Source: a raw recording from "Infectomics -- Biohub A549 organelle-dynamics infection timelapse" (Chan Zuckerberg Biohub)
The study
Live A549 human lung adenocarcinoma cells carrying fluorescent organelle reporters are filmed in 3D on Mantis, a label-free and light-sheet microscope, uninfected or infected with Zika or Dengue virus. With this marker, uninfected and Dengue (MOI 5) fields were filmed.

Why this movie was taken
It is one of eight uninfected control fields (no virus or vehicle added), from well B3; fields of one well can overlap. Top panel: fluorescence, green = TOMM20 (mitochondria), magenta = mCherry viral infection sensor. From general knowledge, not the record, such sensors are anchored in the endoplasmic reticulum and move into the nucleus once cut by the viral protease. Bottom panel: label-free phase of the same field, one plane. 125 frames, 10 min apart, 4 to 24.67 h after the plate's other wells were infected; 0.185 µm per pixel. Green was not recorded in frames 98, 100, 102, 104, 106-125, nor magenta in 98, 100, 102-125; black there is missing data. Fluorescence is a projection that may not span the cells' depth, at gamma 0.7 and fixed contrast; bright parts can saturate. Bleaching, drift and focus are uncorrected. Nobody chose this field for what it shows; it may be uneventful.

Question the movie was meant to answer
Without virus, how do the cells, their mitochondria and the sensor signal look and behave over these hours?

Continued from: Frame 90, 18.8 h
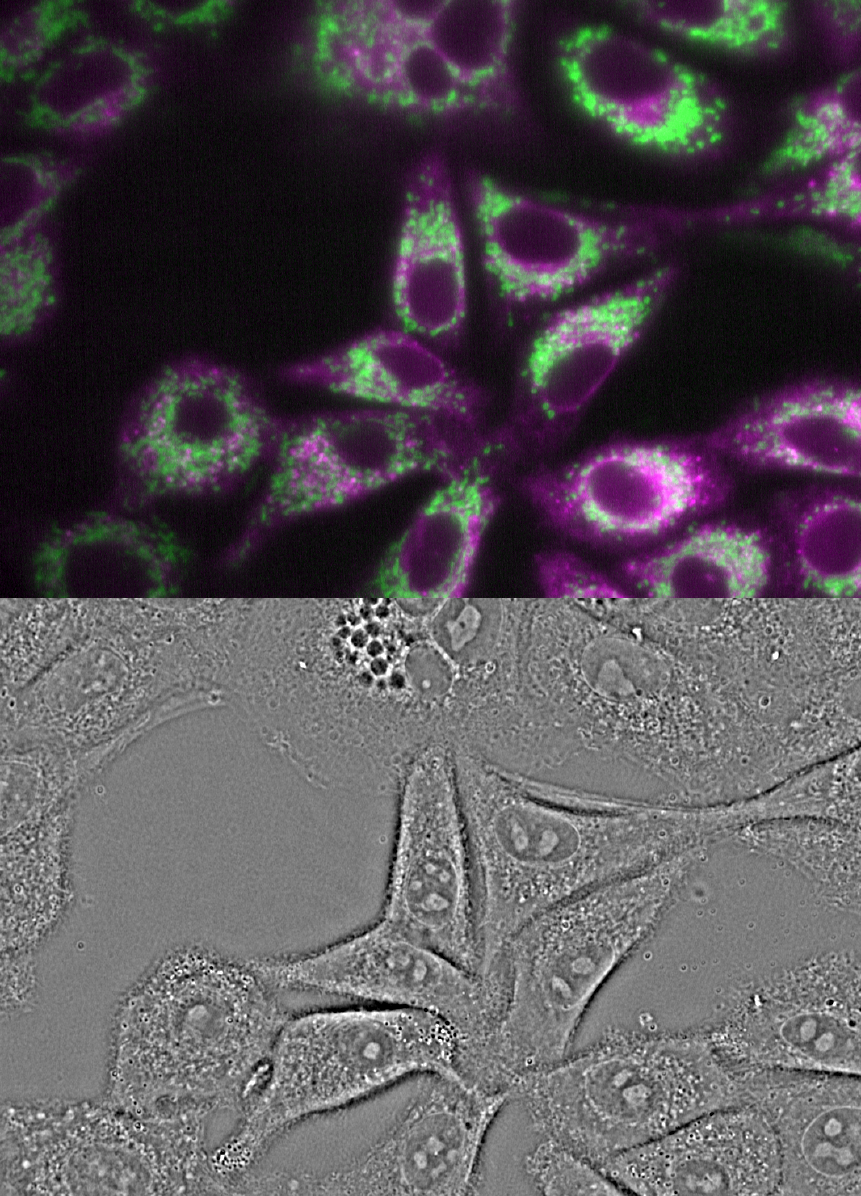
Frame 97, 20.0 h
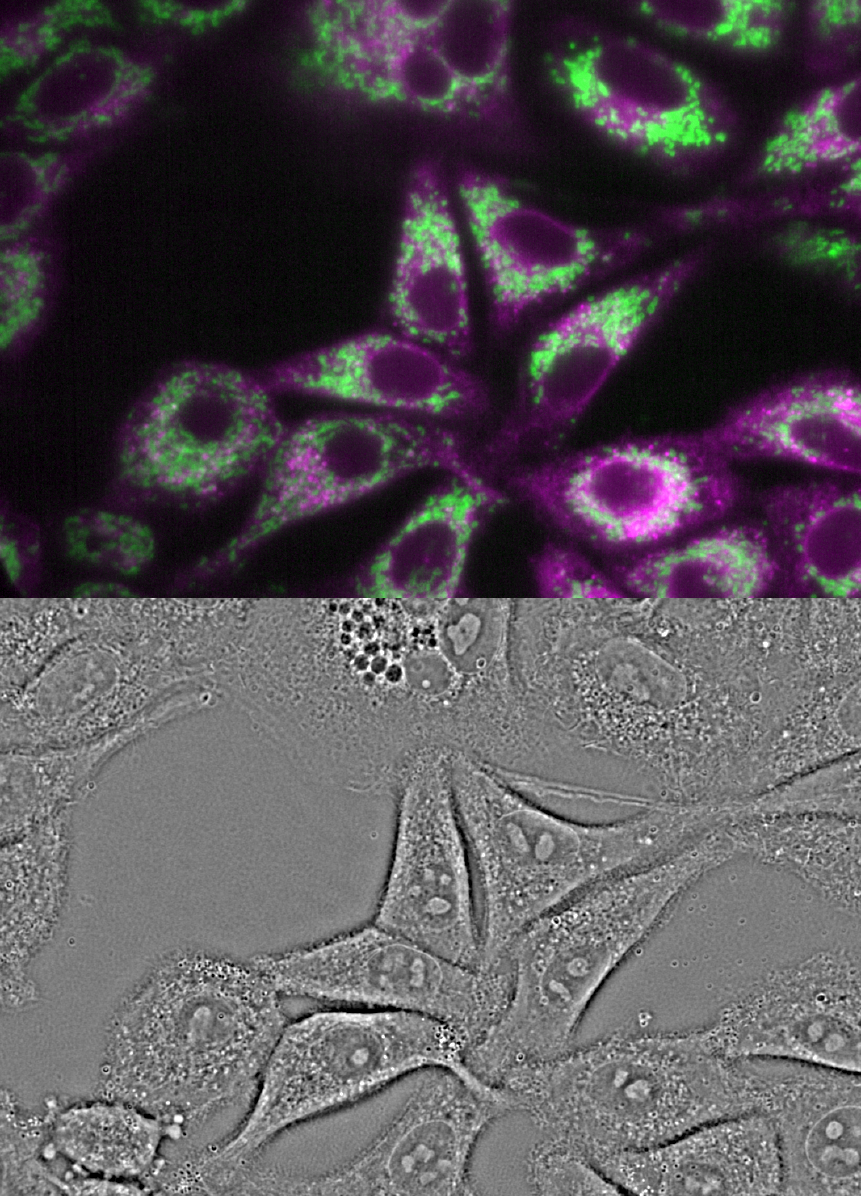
The lower-left cell now divides, again without virus. It is still flat with a visible nucleus at 19.0 h, is rounded by 19.3 h, and stands on retraction fibres at 19.7 h. By 19.8 h it has given rise to two bodies, one cut off by the field edge. At 20.0 h the visible daughter is covered in blebs, with short mitochondria inside and a spreading margin not yet restored. The timing, just after separation, supports my reading of blebs as mitotic exit; its recovery is still to be seen.

The left cell's daughters settle in: their nuclei look rounder and broader, and mitochondria spread along both cell bodies. The lower central daughter pushes its upper taper toward the migrating cell's tether. Sensor signal extends into the tip while mitochondria stay near the nucleus, as expected if actin-led extension outruns organelle transport. The tether itself thins beside the upper daughter, leaving fine strands, probably as it is slowly withdrawn.

Undivided cells show no clear nuclear mCherry rise.

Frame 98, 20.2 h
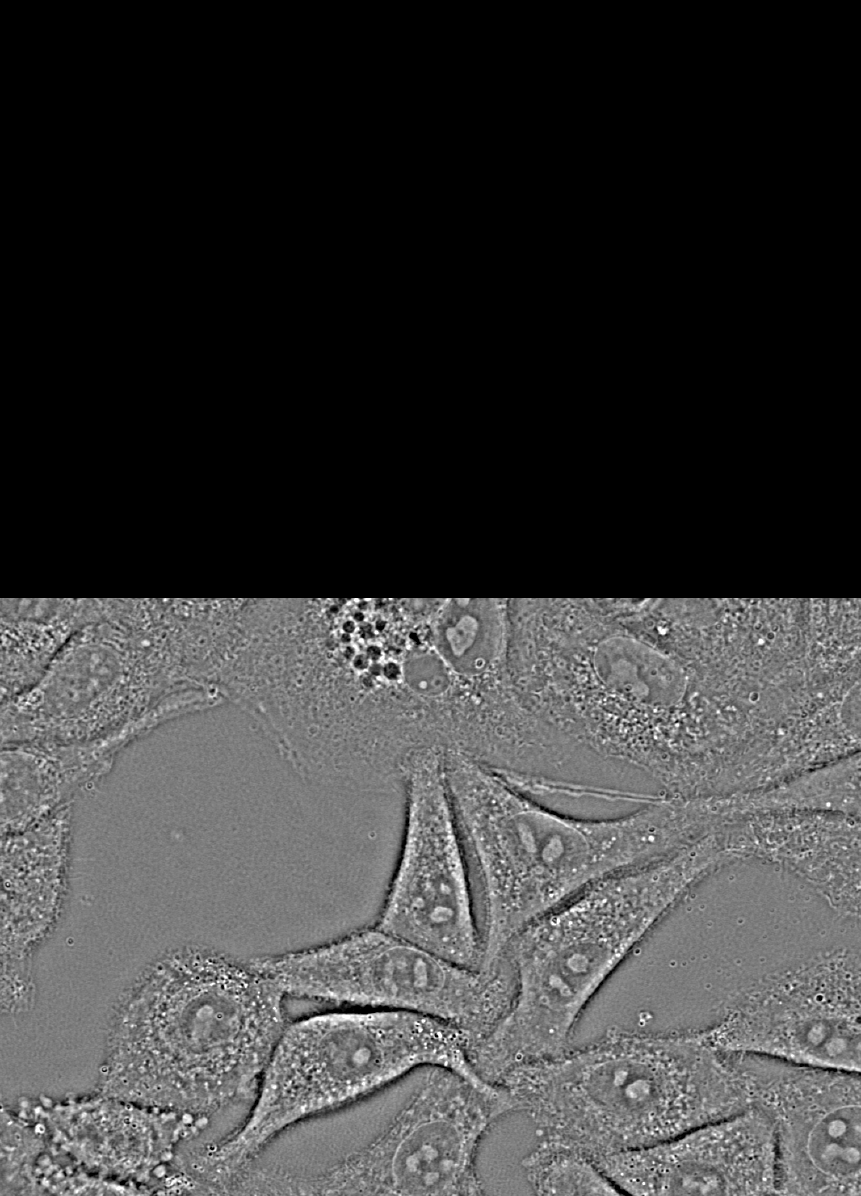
The blebbing daughter at lower left is beginning to re-spread, which supports reading its blebs as part of mitotic exit rather than death. Within ten minutes its body has broadened along the substrate and its interior looks flatter and more granular, while the remaining blebs cluster mostly at its two ends. Cortical contractility is probably falling as new adhesions and actin-rich margins form; a dying cell would more likely shrink and keep blebbing all round. Recovery is not complete, because no clear nucleus with nucleoli can be made out yet.

The upper daughter of the left cell looks slightly slimmer, with a wider gap from the upper central daughter, perhaps through mild contraction, but ten minutes is too short to call this a trend. The other cells keep their shapes, nucleoli and contacts.

Neither fluorescence channel was recorded here, so this moment says nothing about mitochondria or sensor location.

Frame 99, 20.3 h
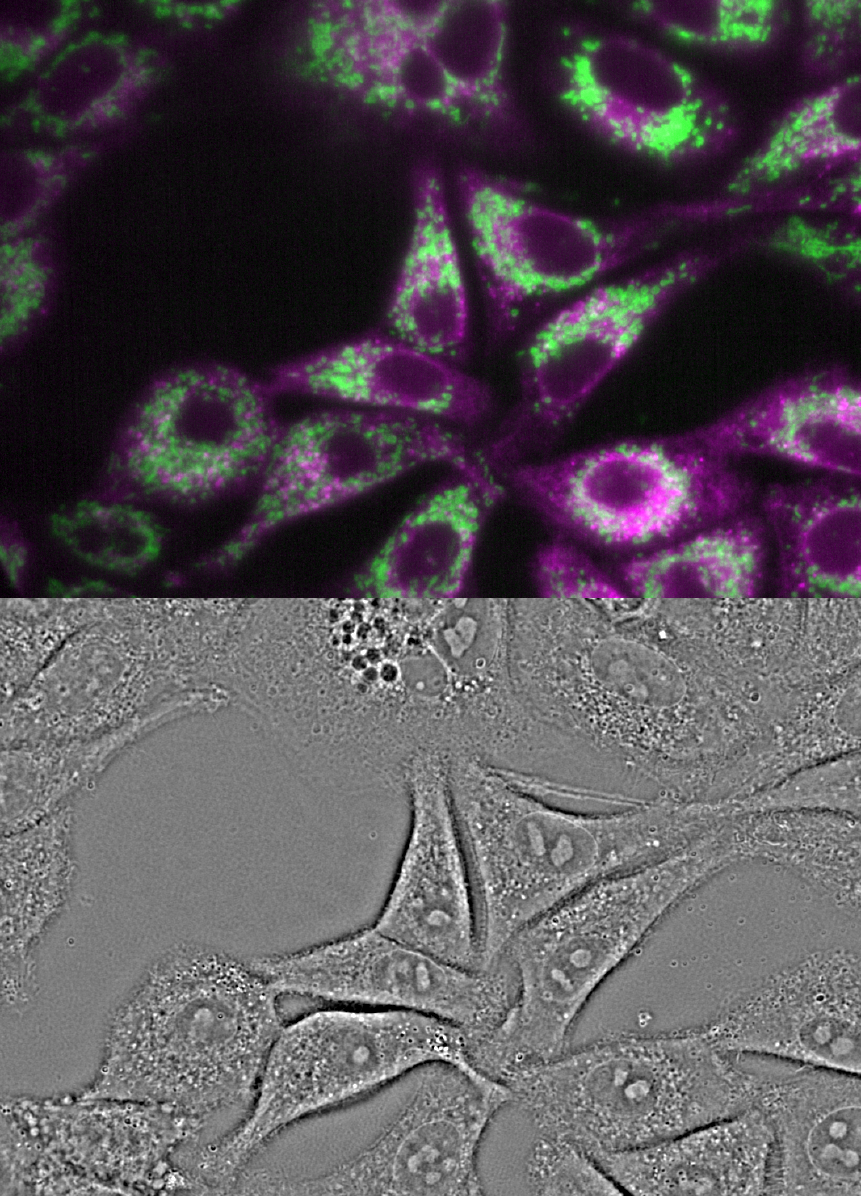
The blebbing daughter at lower left has probably rebuilt its nucleus, so its recovery from mitosis is well under way. TOMM20-labelled mitochondria now ring an oval, organelle-poor centre, and in phase the body is flatter, with fewer blebs along its margin. Nucleoli are still not clear, but a dying cell would be unlikely to spread and reorganise like this. Its sensor signal is dim.

The other cells hold their shapes and contacts. The left cell's upper daughter keeps its gap from the central daughter, so the slight slimming at 20.2 h has not progressed.

In the central daughters, many mitochondria are short and rounded with dim centres, whereas a neighbour at the right edge still has fine, branching tubules. This form has been present since about 17 h, so it is a slow, lasting shift and not a response to the missing exposure at 20.2 h. Because TOMM20 marks the outer membrane, it suggests swollen or curled mitochondria; in other cells, mitochondria that lose membrane potential shorten into indented spheroids that can look like rings (PMC5762872). Accumulated light stress is one possible cause. mCherry still traces nuclear rims and puncta, with no clear nuclear rise.

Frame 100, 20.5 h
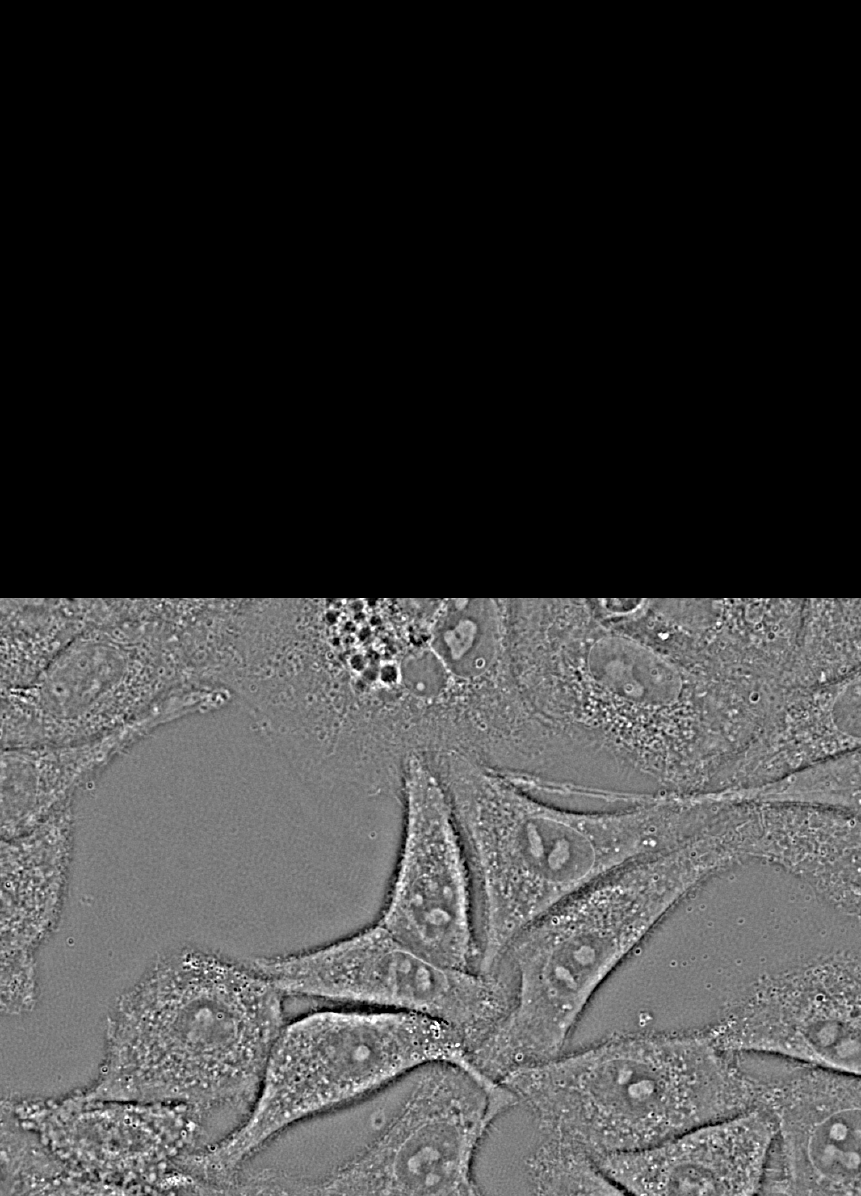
The upper central daughter is probably spreading a thin lamella into the space beside the left cell's upper daughter. In phase, its upper left corner now reaches close to that neighbour's tip, narrowing the top of the gap between them, while its nucleus and paired nucleoli hardly move. This speed and place fit local actin-driven protrusion rather than movement of the whole cell. The neighbour's tip looks more sharply bounded where it meets the vesicle-laden cell, perhaps from slight contraction, though a small focus change could add to this.

At lower left, the post-mitotic daughter stays adherent and granular but still has small blebs along its margins, and no nucleoli can be made out. It is not rounding up or shrinking markedly, so slow recovery remains the better reading than death, though it is unfinished.

Other cells keep their nucleoli and contacts. With no fluorescence recorded, the ring-shaped mitochondria and sensor location cannot be followed here.

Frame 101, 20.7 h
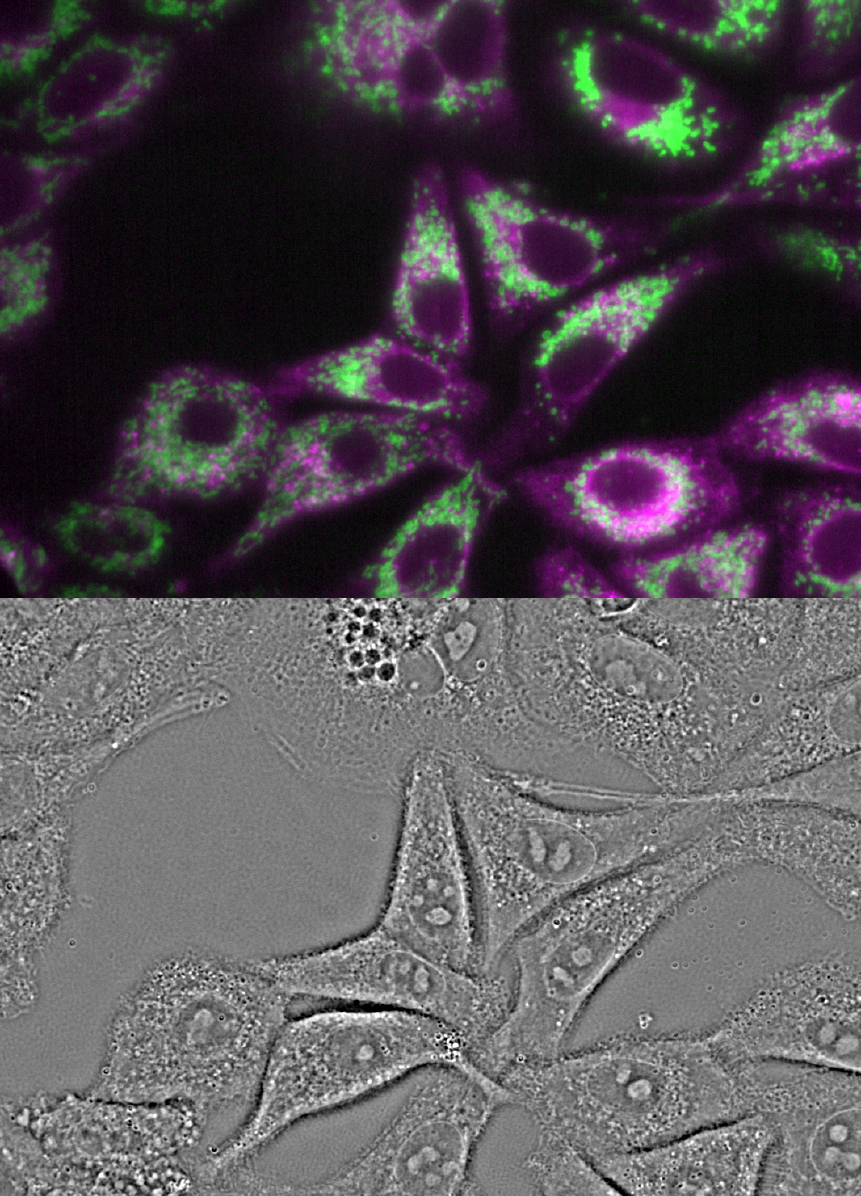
The rounded, dim-centred mitochondria persist in the central daughters. In both daughters and the sensor-bright cell below, TOMM20 outlines many such bodies, while the cell at the lower edge still sends slender tubules into its tip and the right-edge neighbour keeps fine ones. If illumination is similar across the field, light stress alone would not explain the difference; cells probably also differ in sensitivity or fission–fusion balance.

The taut cell below the left cell's daughters still packs its refractile granules, the dark-rimmed droplets or vesicles it has carried since early in the movie, into the right-hand neck. They crowd the narrowest part of a stretched cell whose nucleus and nucleolus hardly change, so this is organelle crowding and not blebbing or death.

At lower left, mitochondria still ring the post-mitotic daughter's probable nucleus, though small marginal blebs remain. The vesicle-laden cell raises a few fine folds on its broad lamella, probably ruffles.

mCherry stays in perinuclear puncta and thin nuclear rims. In two undivided cells, the taut cell and its left neighbour, nuclear mCherry is about a third lower than at 6.7 h, so the sensor shows no nuclear rise; bleaching or less overlying cytoplasm could explain the fall.

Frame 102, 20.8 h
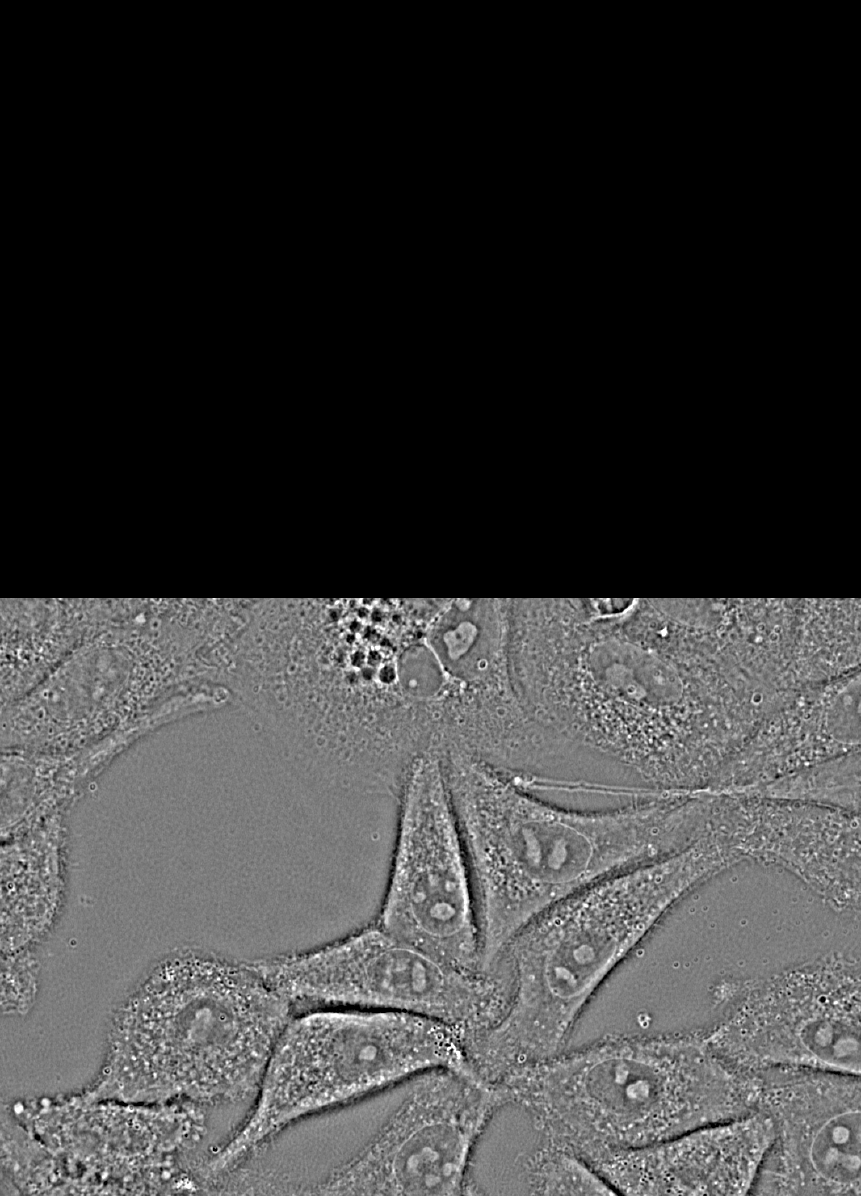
Little changes in these ten minutes, and what does change is at the cell margins. The fine folds on the vesicle-laden cell's lamella have gone, as expected of short-lived ruffles driven by local actin assembly. The right-edge neighbour now carries a small rounded, granular bulge at its free upper left margin, perhaps a new ruffle or bleb.

The taut cell stays stretched between its attachments. Its refractile granules remain packed in the right-hand neck, shifting only slightly, and its nucleus and nucleolus are unchanged, so the strained end is stable and shows no sign of death.

At lower left, the post-mitotic daughter remains spread, but small blebs persist along its margin and nucleoli are still unclear, so its recovery is slow. The other cells keep their nucleoli and contacts. Fluorescence was not recorded, so mitochondria and sensor cannot be assessed.

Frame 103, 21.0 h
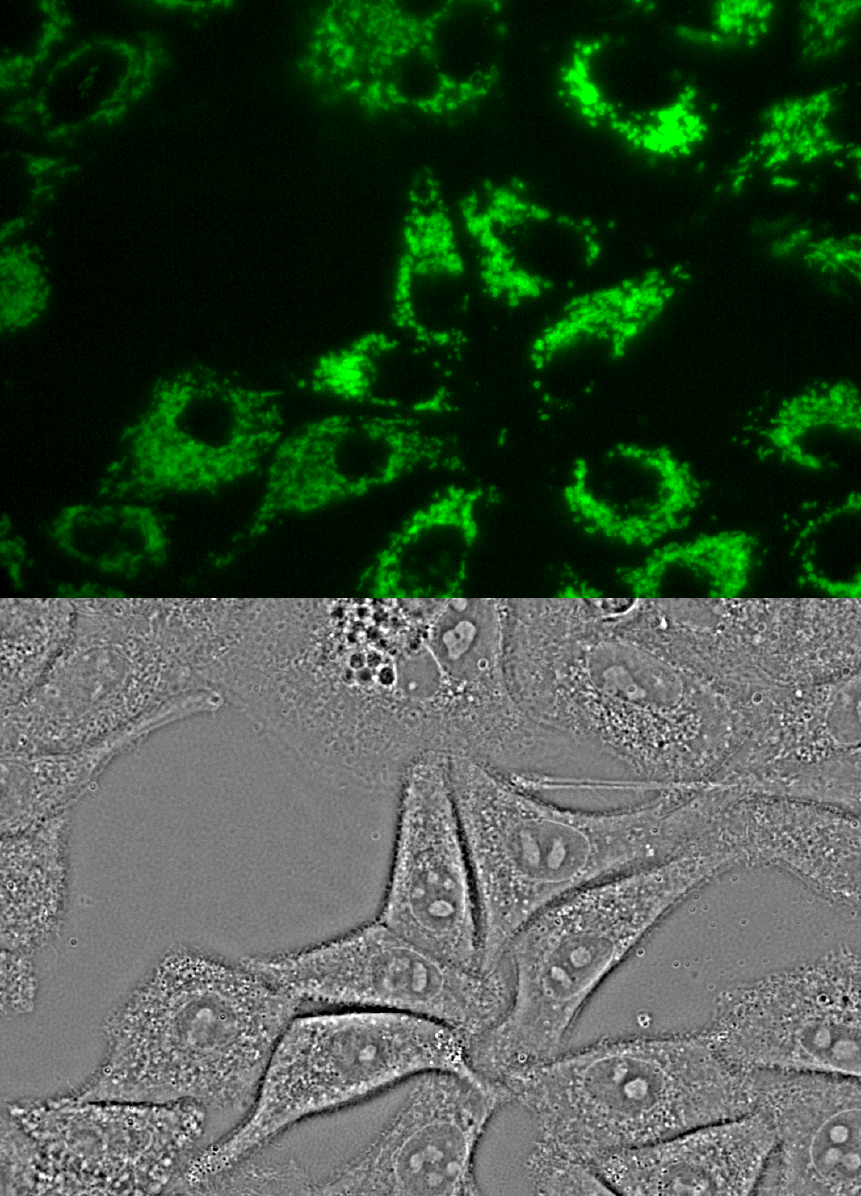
The central daughters keep their rounded, dim-centred mitochondria at 21.0 h, so this altered form has now lasted about four hours while the cells stay spread with clear nucleoli. TOMM20 outlines such bodies in both, in the left cell's upper daughter and in the cell below them; rods and short tubules survive toward the right edge. Swelling or curling remains the likeliest reading, but outer-membrane shape cannot report membrane potential or respiration. The lower central daughter keeps most of its mitochondria on the taper side of its nucleus, with only a few on the other side.

At lower left, the post-mitotic daughter's margin looks smoother, with fewer blebs along its upper edge, and mitochondria still encircle its probable nucleus. This again favours slow mitotic recovery, although nucleoli remain unclear. The right-edge neighbour's small bulge has flattened into its margin, so it was probably a passing ruffle or bleb.

The sensor was not recorded, so its location cannot be judged.

